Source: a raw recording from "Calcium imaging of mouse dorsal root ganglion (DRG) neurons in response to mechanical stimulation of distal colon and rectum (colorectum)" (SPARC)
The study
The authors keep ganglia attached to the colorectum in warm Krebs solution, stimulate the gut mechanically (distension, mucosal shear) and then chemically, and image whole ganglia to find which neurons respond and where they lie. Mice belong to saline or zymosan groups.

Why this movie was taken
It is one of many recordings collected across ganglia, animals and stimuli, not chosen for what it shows. It films an L5 ganglion of a saline-group female, 16.7 weeks. From the file name, the stimulus is probably graded colorectal distension (15 to 60 mmHg); onset times are not recorded. VGLUT2 sensory neurons express GCaMP6f (brighter when calcium rises); only a small share of a ganglion's neurons serve the colon. Top: widefield fluorescence, reduced in size. Bottom: same field, aligned, showing each spot's rise over baseline relative to its surroundings (black none, white 4%), lightly smoothed; it hides field-wide changes, and focus shifts, movement or debris can light it up. Rings or crescents when tissue shifts are probably dust. 175 frames, 0 to 34.8 s, one in 12 kept, so brief events can be missed. Scale not recorded; the record's frame rate does not fit this file.

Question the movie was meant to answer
Do any neurons in this ganglion change calcium during the recording, and if so which, where and when?

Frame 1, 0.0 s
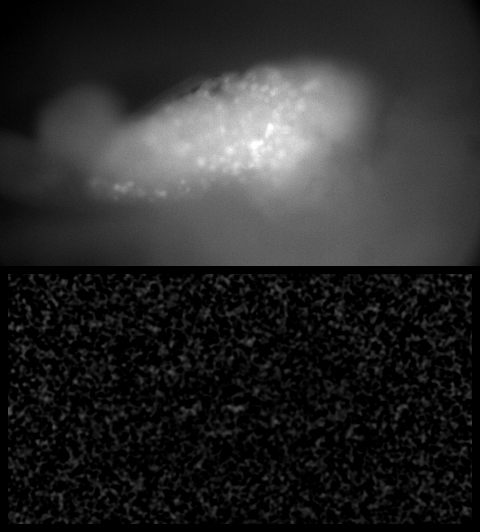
The system is a living L5 dorsal root ganglion still wired to the gut, holding the cell bodies of sensory neurons whose single axon splits, one branch running to the periphery and the other to the spinal cord. In colonic afferents, stretch of the gut wall is known to open mechanosensitive channels in the endings. Spikes then travel up the axon and can invade the soma, where voltage-gated calcium channels open and GCaMP6f brightens within a fraction of a second, fading more slowly as calcium is cleared. The distension probably used here asks which somata receive such spikes. Few should: in an earlier study with this kind of preparation, only 7 of 791 responding colorectal afferents lay in L5, all of them high-threshold, against about 91% in L6 (PMC6513768). Most L5 neurons serve the hindlimb and skin.

At this moment the ganglion appears to be at rest. Many VGLUT2 somata are resolved as bright dots, packed through the middle of the ganglion and strung along its lower margin, within a haze from deeper, out-of-focus cells. Their steady brightness reflects reporter level, resting calcium and depth, so the brightest cells are not necessarily firing. The rise map is mostly fine mottle, equal inside and outside the ganglion. A few faint, flattened streaks stand just above it in the mid-ganglion, but none has the round outline of a soma.

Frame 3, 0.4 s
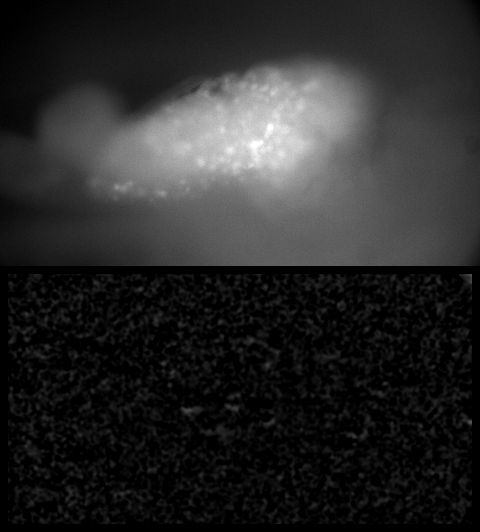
The sensory neurons stay at rest as far as this interval can show: no VGLUT2 soma gains a round, cell-shaped GCaMP6f rise of the kind expected if a volley of spikes from the gut invaded it. The brightest cells in the middle of the ganglion and the string along its lower margin keep the same relative brightness, consistent with steady resting calcium.

A few faint, flattened streaks hold through 0.2 and 0.4 s in the mid-ganglion, beside the bright central cluster on the side of the ganglion's narrow end, with a fainter one slightly below it. They are wider than they are tall, do not outline single somata, and similar faint marks lie beyond the ganglion. The tissue itself does not measurably move, so a fixed offset of the tissue beneath dust is likelier than firing. A weak calcium rise in deep, blurred cells cannot be excluded; it would have to grow and round up in place.

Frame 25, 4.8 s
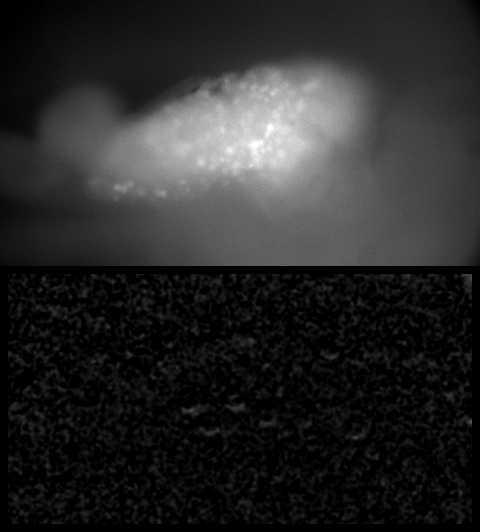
The sensory neurons remain quiet through 4.8 s. No VGLUT2 soma shows a distinct, cell-shaped GCaMP6f rise, and the central cluster and the string along the lower margin keep their relative brightness. The ganglion also lies almost perfectly still, with its somata holding position to within a few hundredths of a cell diameter. Nothing yet suggests that the gut has been stretched hard enough to tug on the tissue.

The mid-ganglion streaks persist almost unchanged for over four seconds, neither growing nor rounding up. GCaMP6f typically fades within about a second after a brief burst, so a neuronal source would need steady firing in several places at once. Similar flattened arcs appear near the far end and just outside the ganglion, where no somata are resolved. Because the tissue is still, the streaks are best read as a constant offset between the ganglion's present position and the one the rise is measured against, seen through dust.

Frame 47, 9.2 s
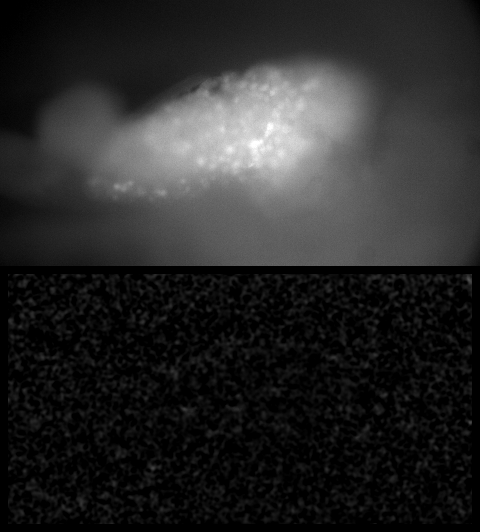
The ganglion makes its first clear movement, and its neurons show no calcium response to it. From 8.0 s the central cluster, the lower-margin string and the upper-margin somata all begin to slide together toward the upper margin, quickly at first and then in a slow creep, reaching less than a tenth of a soma's width by 9.2 s, while the whole field dims very slightly. No VGLUT2 soma develops a round GCaMP6f rise.

This is probably the first step of gut distension pulling on the attached nerve. In two other distension recordings of this dataset the ganglion shifts or the field dims in four steps of about five seconds, at similar intervals, as expected of the 15 to 60 mmHg series used in this kind of preparation (PMC6513768). Pressure itself is not recorded, so a single shift cannot prove it.

The flattened mid-ganglion streaks hold until about 7.8 s, weaken by 8.4 s and almost merge with the mottle by 9.2 s, together with the arcs outside the ganglion. That shared fade follows the tissue's change of position beneath dust, not several afferents falling silent together.

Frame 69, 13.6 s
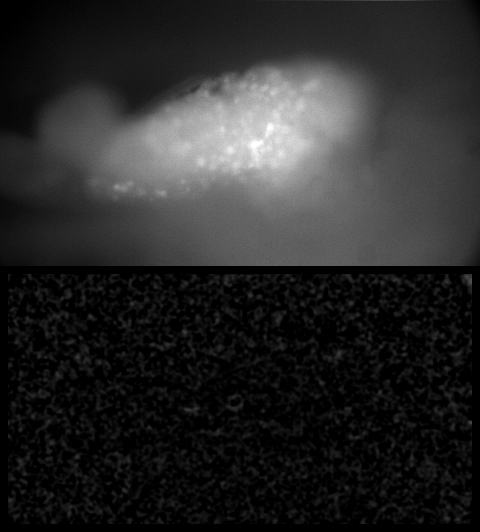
The first pull on the ganglion ends without a detectable calcium response. The tissue holds its new position from 8.0 s to about 12.4 s, then slides most of the way back between 12.4 and 13.0 s. A hold of about four and a half seconds is close to the five-second pressure steps used in this kind of preparation (PMC6513768), so this was probably the first, weakest distension step. No VGLUT2 soma fills in as a round GCaMP6f rise during it, and the central cluster and the lower-margin string keep their relative brightness. If the step was 15 mmHg, no low-threshold colonic afferent here responds visibly.

The mid-ganglion marks are almost lost around 11.4-12.2 s, and two flattened streaks return at 12.8 s, at sites marked earlier, as the tissue moves back. By 13.6 s the one nearer the bright cluster has become a faint, hollow ring. A cytoplasmic reporter excluded from the nucleus could in principle outline a firing neuron this way, but the ring is wider than the resolved somata beside it and no matching cell brightens. Dust against moving tissue is therefore likelier.

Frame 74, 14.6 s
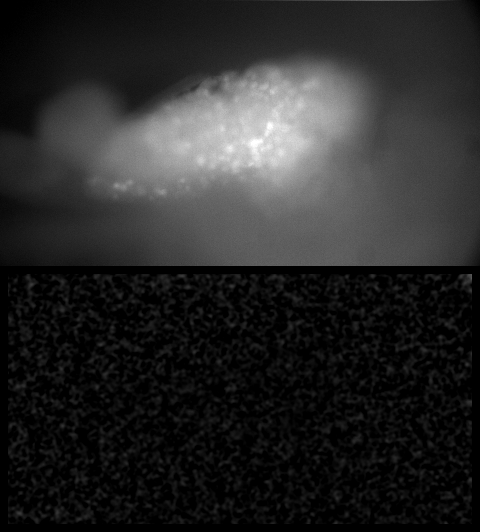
The ganglion is pulled a second time, and no resolved neuron has responded by 14.6 s. Between 14.2 and 14.4 s the central cluster, the lower-margin string and the upper-margin somata all jump together toward the upper margin by roughly a sixth of a soma's width, farther and faster than at 8.0 s. The interval of just over six seconds matches the spacing of steps in other distension recordings of this dataset, so this is probably the start of the second pressure step. Any response in a VGLUT2 soma is still within the mottle.

The ring beside the bright cluster opens into a crescent by 13.8 s and flattens into a streak by 14.0 s. It weakens along with its neighbouring streak at 14.2 s, and both sink into the mottle by 14.4-14.6 s. A firing neuron should brighten and fade within a fixed outline, because its calcium changes while its soma does not. Marks that change shape and vanish together as the tissue jumps fit fixed dust instead, which weakens the firing-neuron alternative raised at 13.6 s.

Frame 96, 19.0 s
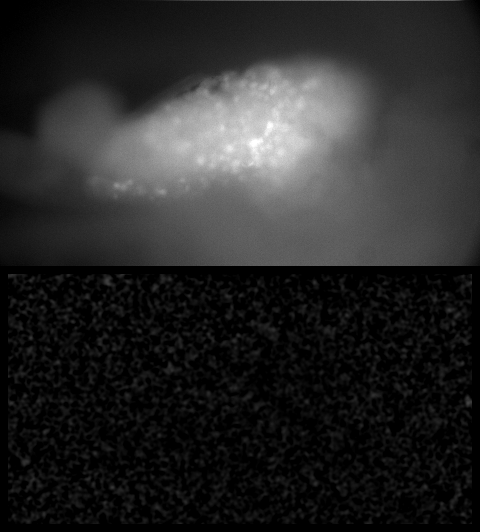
One neuron, or a small group lying below focus, probably takes in calcium at the upper margin of the ganglion, toward its rounded far end, as the second pull begins. A compact patch is absent at 14.4 s, clear by 14.8 s, peaks at about 1.4% around 15.6-16.0 s, then fades through 17.8 s and is lost by 18.2 s. No other site in the ganglion rises comparably.

The timing favours a gut afferent. The rise starts within about 0.4 s of the ganglion's jump, and no such rise accompanied the weaker pull at 8.0-12.4 s. It fades while the tissue still holds, and even creeps slightly onward, until 19.0 s, which displacement alone would not produce but a burst that adapts would. If the pulls are rising pressure steps, this cell's threshold lies between the first and second. The patch is ragged and wider than a sharp soma, as expected of a blurred cell; a local focus change at the edge cannot be wholly excluded.

A very faint mid-ganglion streak is present from 14.8 s, and a faint smudge at 19.0 s lies along the margin from the patch, so it is not a clear repeat. The resolved central and lower-margin somata stay quiet.

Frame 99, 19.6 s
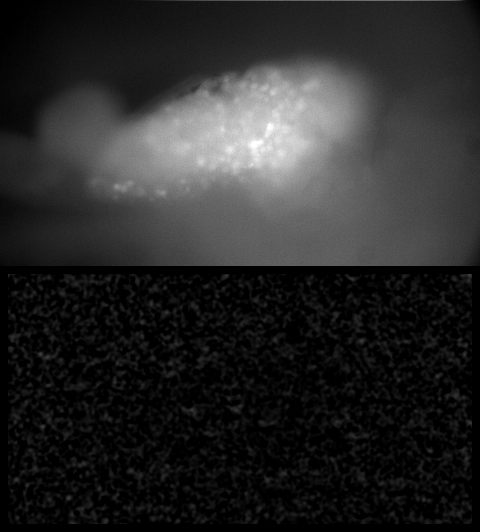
The second pull is released, and the sensory neurons are quiet. Between 19.0 and 19.2 s the bright somata, the lower string and the upper-margin cells all drop together, and they sit lower still by 19.6 s. The hold from 14.4 to 19.0 s lasted close to five seconds, slightly longer and larger than the first, as a stepped distension series would give. No VGLUT2 soma gains a round GCaMP6f rise, and the central cluster and lower-margin string keep their relative brightness. The upper-margin smudge at 19.0 s is already lost in the mottle at 19.2 s, so it gives no support for a second calcium event there.

The streaks flanking the bright cluster begin to emerge at 19.2 s, are clearer by 19.4 s and bend into shallow arcs by 19.6 s, with a similar mark beyond the ganglion's rounded end, where no somata are resolved. They appear as the whole tissue drops, so tissue sliding beneath dust explains them better than several afferents firing together.

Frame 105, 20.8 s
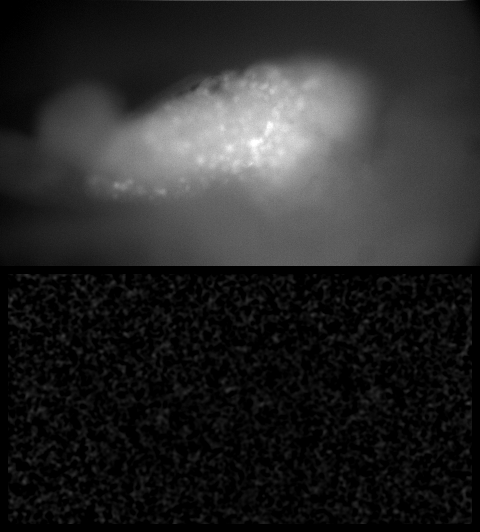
The ganglion is pulled for a third time, and no neuron has yet responded. It stays low until 20.6 s, then jumps toward the upper margin by about a fifth of a soma's width by 20.8 s, passing the level it held during the previous pull. The onsets at about 8.0, 14.3 and 20.7 s are evenly spaced, which a pressure series explains better than irregular gut contraction or handling. No VGLUT2 soma gains a round GCaMP6f rise, the central cluster and lower-margin string keep their relative brightness, and the upper-margin candidate site is still within the mottle.

The paired mid-ganglion arcs are clearest around 19.8-20.0 s, persist through 20.4 s, weaken at 20.6 s and are almost gone by 20.8 s. They last through the interval between pulls, when the tissue lies lowest, and vanish as it jumps. Marks that track tissue position in this way fit dust over moving tissue better than two afferents starting and stopping together.

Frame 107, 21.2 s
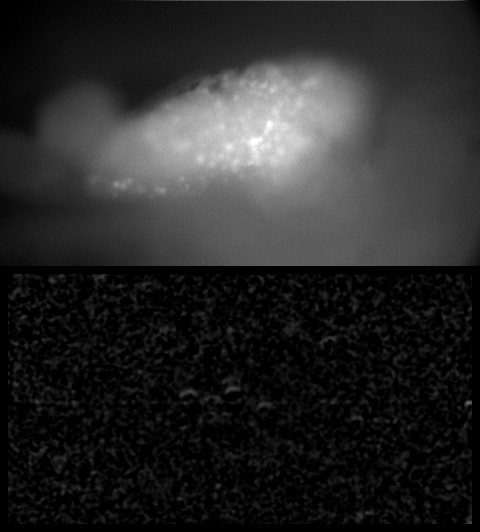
The third pull is still growing, and the upper-margin neuron may be starting to respond again. The somata continue moving together toward the upper margin through 21.2 s, to more than twice the displacement gained at the same point of the second pull. A faint, ragged patch lies at the upper-margin candidate site at 21.2 s, only slightly above the mottle. A renewed burst as the gut is stretched further would fit, but at this strength it is not secure. The resolved VGLUT2 somata keep their relative brightness and show no round GCaMP6f rise.

The mid-ganglion marks return together by 21.0 s and sharpen by 21.2 s into thin arcs, all bowed upward over a darker underside. Several separate neurons would be unlikely to brighten along the same edge at once, whereas stationary dust over shifting tissue would produce this. A similar thin arc near the rounded end lies clearly apart from the candidate site, so it does not count against that site.

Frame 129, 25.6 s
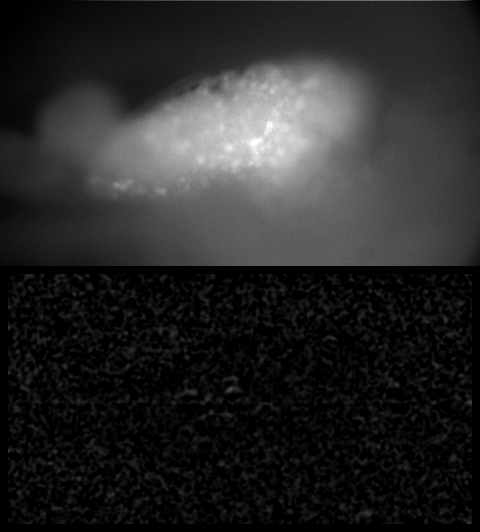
The upper-margin neuron probably takes in calcium again during the third pull, more weakly than before. A faint patch holds at the candidate site through about 23.6 s, at roughly 0.6-0.9%, and weakens from 24.0 s while the ganglion is still displaced. Its place within the tissue is the same as at 15-16 s, although the tissue has since moved by about a fifth of a soma's width. The resolved VGLUT2 somata keep their relative brightness and show no round rise.

The pull lasts from 20.8 to 25.4 s, creeping onward all the time, and is released between 25.4 and 25.8 s. It displaces the somata by nearly half their width, more than twice the second pull, for the same time of close to five seconds. Equal holds of growing size are what a stepped pressure series would produce, so distension is now much the likeliest cause.

The mid-ganglion arcs persist through the pull and fade with it, leaving only faint remnants at 25.6 s. A thin straight line across the whole field, beyond any tissue, follows the same course. No neuron could produce it; it is probably a camera-row pattern exposed by realigning shifted tissue.

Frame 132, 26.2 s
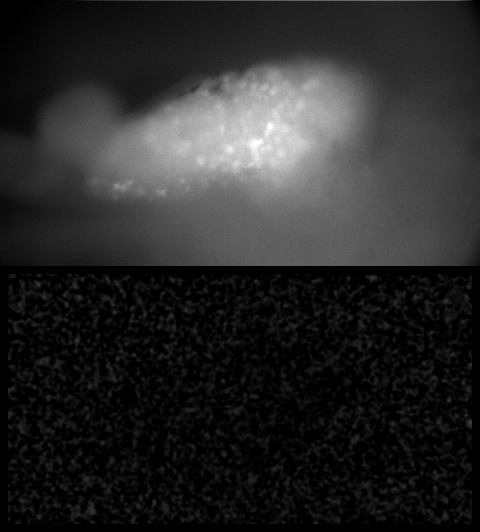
The sensory neurons rest as the ganglion finishes returning from the third pull. The somata drift slightly lower through 26.2 s, and the last mid-ganglion arcs, barely detectable at 25.8 s, are gone by 26.0 s, which again ties those marks to tissue position rather than to calcium.

With the movement marks gone, this is one of the cleaner moments to look for firing. No VGLUT2 soma rises above the mottle, the bright cells keep their relative brightness, and the upper-margin site is close to its resting level. If the pulls are distension steps, this is an interval between stimuli, and the quiet upper-margin site is what a gut afferent would be expected to show once the stretch is removed. Cells firing too weakly or too deep for GCaMP6f to show remain possible.

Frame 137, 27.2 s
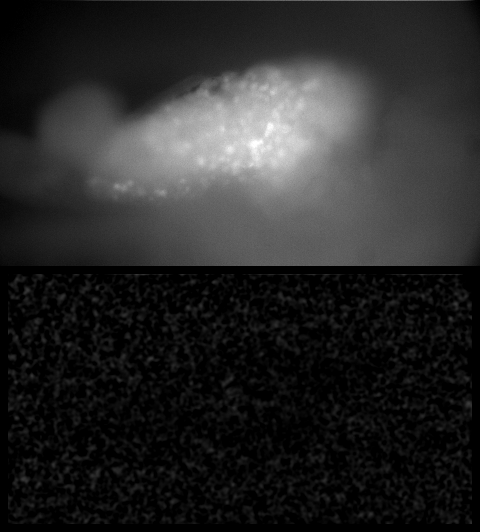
The sensory neurons remain at rest through 27.2 s in the interval after the third pull. No VGLUT2 soma gains a round GCaMP6f rise, the central cluster and lower-margin string keep their relative brightness, and the upper-margin candidate site shows no compact patch.

Two flattened mid-ganglion streaks return very faintly around 26.6 s and are clearest at 26.8-27.0 s, as the tissue settles a very little lower. By 27.2 s the one farther from the bright cluster is lost, while the nearer one has given way to a ragged, oblique mark slightly higher up. A spiking neuron's calcium signal should stay within its soma rather than change outline and position within a fifth of a second, so tissue movement beneath dust is likelier. The resolved somata have not yet shifted, but the whole field dims slightly at 27.2 s, as it did when earlier pulls began. A further step would be due at about this time.

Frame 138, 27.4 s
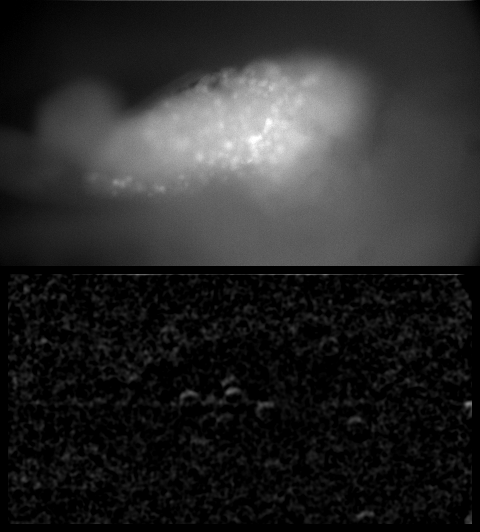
The ganglion jerks abruptly toward its upper margin, the fourth and largest pull of an evenly spaced series. Between 27.2 and 27.4 s the bright central cluster, the lower-margin string and the blurred neighbouring lobe all move up together by about half a soma's width. The onset falls about six and a half seconds after the third, as the first three pulls would predict. Four evenly timed pulls of growing size match graded distension, and other distension recordings of this dataset show the same schedule. This is therefore almost certainly the highest pressure step reaching the ganglion through the attached gut and nerve, although pressure itself is not recorded.

The resolved VGLUT2 somata keep their relative brightness as they move, and none gains a filled, round GCaMP6f rise in this first moment. The sharp arcs beside the cluster appear together with matching arcs beyond the rounded end and in cell-free surroundings, while the straight line strengthens. This fits fixed dust against displaced tissue, not simultaneous firing. A small response near the arcs could be masked.

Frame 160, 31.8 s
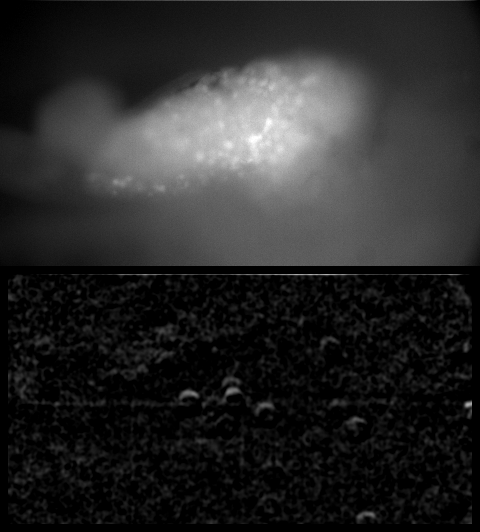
Two separate sites probably show neurons taking in calcium while the ganglion is held in its fourth pull. At the upper-margin site a compact patch rises from 27.6 s, is clearest at 28.4-28.8 s and fades by about 31 s, although the tissue does not relax. This third rise lies at the same place within the tissue as those of the second and third pulls, while dust has shifted by half a soma's width relative to it. A cell that answers three stronger pulls but not the weakest behaves like a high-threshold gut afferent, the only class found in L5 in an earlier study (PMC6513768). The rise does not grow with the pull and stays near 1%, so the reading is probable rather than proven.

A second compact patch appears in the mid-ganglion from about 30.2 s, on the side of the central somata facing the lower-margin string, is clearest at 30.6-30.8 s and is lost by 31.2 s. The tissue is still meanwhile, so a brief burst fits, though dust arcs lie close by.

The neighbouring arcs stay fixed throughout, and a diffuse band along the sloping margin facing the neighbouring lobe is probably the shifted edge. The resolved central and lower-margin somata show no response.

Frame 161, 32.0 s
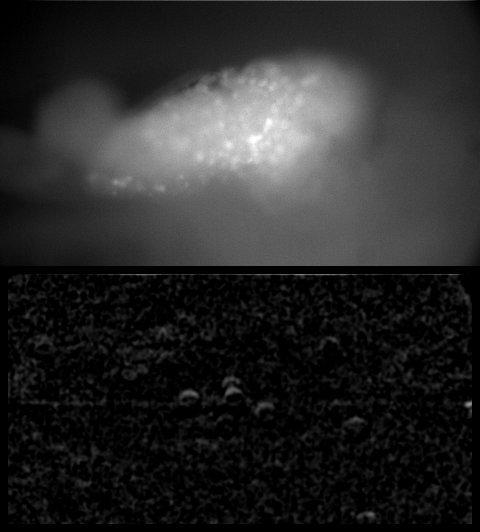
The sensory neurons stay at rest through 32.0 s, and the ganglion still holds its displaced position nearly five seconds into the fourth pull. No VGLUT2 soma gains a filled, round GCaMP6f rise, the central cluster and lower-margin string keep their relative brightness, and no compact patch remains at the upper-margin or mid-ganglion candidate sites. The upper-margin cell has thus fallen silent, or nearly so, before the stretch is removed, as an adapting afferent would.

The arcs beside the cluster, near the rounded end and beyond the tissue all keep their places but dim slightly together. The resolved somata have not measurably moved, so this shared dimming, which includes cell-free surroundings, probably comes from the time-smoothing of the map and not from neurons clearing calcium. A small, faint ring takes clearer shape in the notch facing the neighbouring lobe, where no somata are resolved. It is probably dust within the diffuse band noted earlier, not a firing cell.

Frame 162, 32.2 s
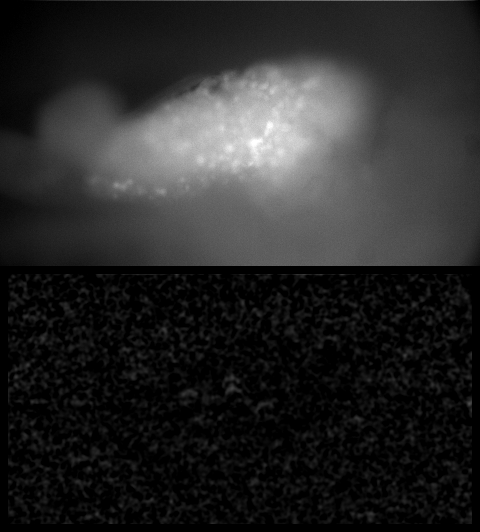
The fourth pull is released, and the neurons again show no immediate calcium response. Between 32.0 and 32.2 s the central cluster, the lower-margin string and the upper-margin somata all drop together by more than a third of a soma's width, reversing most of the jump at 27.4 s. The hold of close to five seconds with abrupt onset and release equals the previous two, as expected when a pressure step is switched off. A gut contraction would be less regular, and in an earlier study with this kind of preparation the bath held nifedipine (PMC6513768), which would suppress it.

The arcs collapse together, inside the ganglion and beyond it, as do the straight line, the diffuse band and the small ring in the notch. That ties all of them to tissue position rather than calcium. Faint mid-ganglion remnants fit a return that is not quite complete. No VGLUT2 soma gains a round GCaMP6f rise, and the upper-margin candidate site stays quiet.

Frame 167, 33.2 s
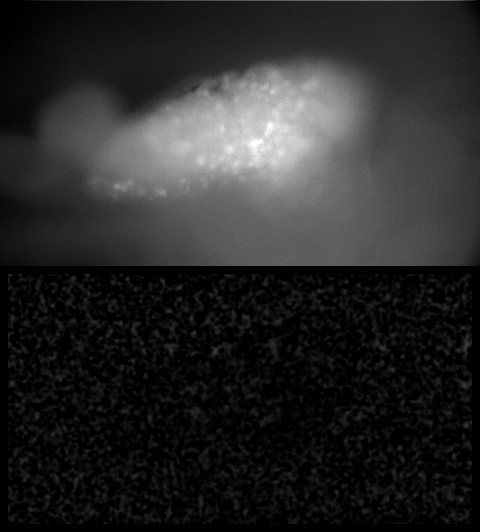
One mid-ganglion neuron, probably lying below focus, takes in calcium again as the ganglion finishes settling back. A faint, compact patch is absent at 32.2 s and present at 32.4 s, on the side of the central somata facing the lower-margin string. It holds its place at 32.6 s, weakens through 32.8-33.0 s and sinks into the mottle by 33.2 s. A rapid rise of about 0.7%, a fixed position and a slower fade fit GCaMP6f reporting a short spike burst.

This is the same place within the tissue as the patch at 30.6-30.8 s, although the tissue has dropped by nearly half a soma's width beneath the dust. A signal that travels with the tissue points to a cell. In the mucosal-shear recording of this ganglion the same spot flashes at least seven times, once before that recording's only abrupt shift, so the cell probably fires on its own. The coincidence with the release may then be chance, though stretch of the axon could have added to it.

The last arcs fade over the same interval. No resolved VGLUT2 soma visibly brightens. Two very faint marks at the upper margin after 32.8 s barely exceed the mottle, so they do not establish another response there.

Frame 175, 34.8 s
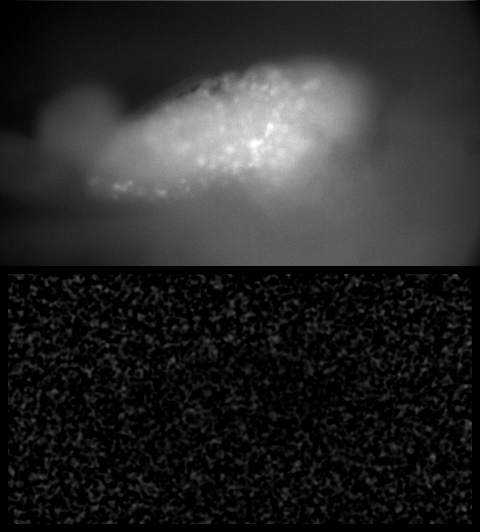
The mid-ganglion neuron takes in calcium once more, now with the tissue lying still. A compact patch at the site active at 30.6 and 32.4 s jumps by about 1% between 33.8 and 34.0 s, stays clear at 34.2-34.4 s and is almost back to its resting level by 34.8 s. A rise within one sampled frame and a fade over about half a second fit a single spike or short burst reported by GCaMP6f, and the somata do not move at this moment. The faint, wider ring in the final frame is no stronger than that frame's coarser mottle. This is therefore probably ongoing firing, not locked to the pulls, in a neuron whose target is unknown.

No resolved VGLUT2 soma brightens, and the upper-margin site stays quiet with the gut presumably relaxed. The movie ends with two probable active cells: this one, and the upper-margin cell that brightened during the second, third and fourth pulls but not the first. Pressure was not recorded with the movie, so the link to distension rests on the regular timing of the pulls.

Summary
The ganglion holds the somata of sensory neurons. When gut stretch drives spikes into colonic afferents, spikes invading the soma open calcium channels and GCaMP6f brightens. Few L5 neurons are expected to serve the colon: 7 of 791 responders in an earlier study, all high-threshold (PMC6513768).

The ganglion was pulled four times as a block, at about 8.0-12.4, 14.3-19.0, 20.7-25.4 and 27.3-32.0 s. The pulls were evenly spaced and grew from about an eighth to just over half a soma's width. The L6 and L1 distension recordings examined share this schedule; the shear recording of this ganglion does not. These are therefore almost certainly the pressure steps. Streaks and arcs came and went with tissue position, as fixed dust would. The resolved somata of the central cluster and lower-margin string stayed quiet. Two blurred sites probably fired: one at the upper margin during pulls two, three and four, and one in the mid-ganglion at 30.6, 32.4 and 34.0 s.

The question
Yes, probably two neurons change calcium. The first lies at the upper margin toward the rounded end. It rose by about 1.4% from 14.6 s, more weakly from 21.0 s and again by about 1.3% from 27.6 s, fading before the second and fourth pulls ended. It did not respond to the first pull and was silent in the shear recording. That fits an adapting high-threshold afferent, if the pulls are 15, 30, 45 and 60 mmHg in order. The second lies in the mid-ganglion, flashes for under a second, and also flashes in the shear recording with little movement, so its activity is probably ongoing and not locked to distension. Both signals keep their place in the tissue while the dust does not. No resolved soma responded; simulated rises of 2% lasting about a second would have been seen during the second pull, but smaller, briefer or arc-masked ones could be missed. Rises near 1% in blurred cells, one beside the tissue edge, leave some doubt.

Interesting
1. Tissue motion gives back the unrecorded stimulus times. Confidence is high, since three distension recordings share the schedule. Synchronised pressure traces would confirm it, and show whether pull size follows pressure.

2. The upper-margin cell may be one of the rare L5 high-threshold colonic afferents. Confidence is moderate: its rise does not grow with the pull, and a local focus change is not fully excluded. All frames, a focal plane centred on it, a calcium-independent red marker, repeated steps in shuffled order and retrograde labelling from the colon would test it.

3. The mid-ganglion cell seems to fire without a matching stimulus. Confidence that it is a neuron is fairly high, but its target is unknown, and it could belong to skin or muscle, or be firing because its axon was cut. Recording with the gut untouched, then blocking conduction in the nerve, would show where its spikes arise.

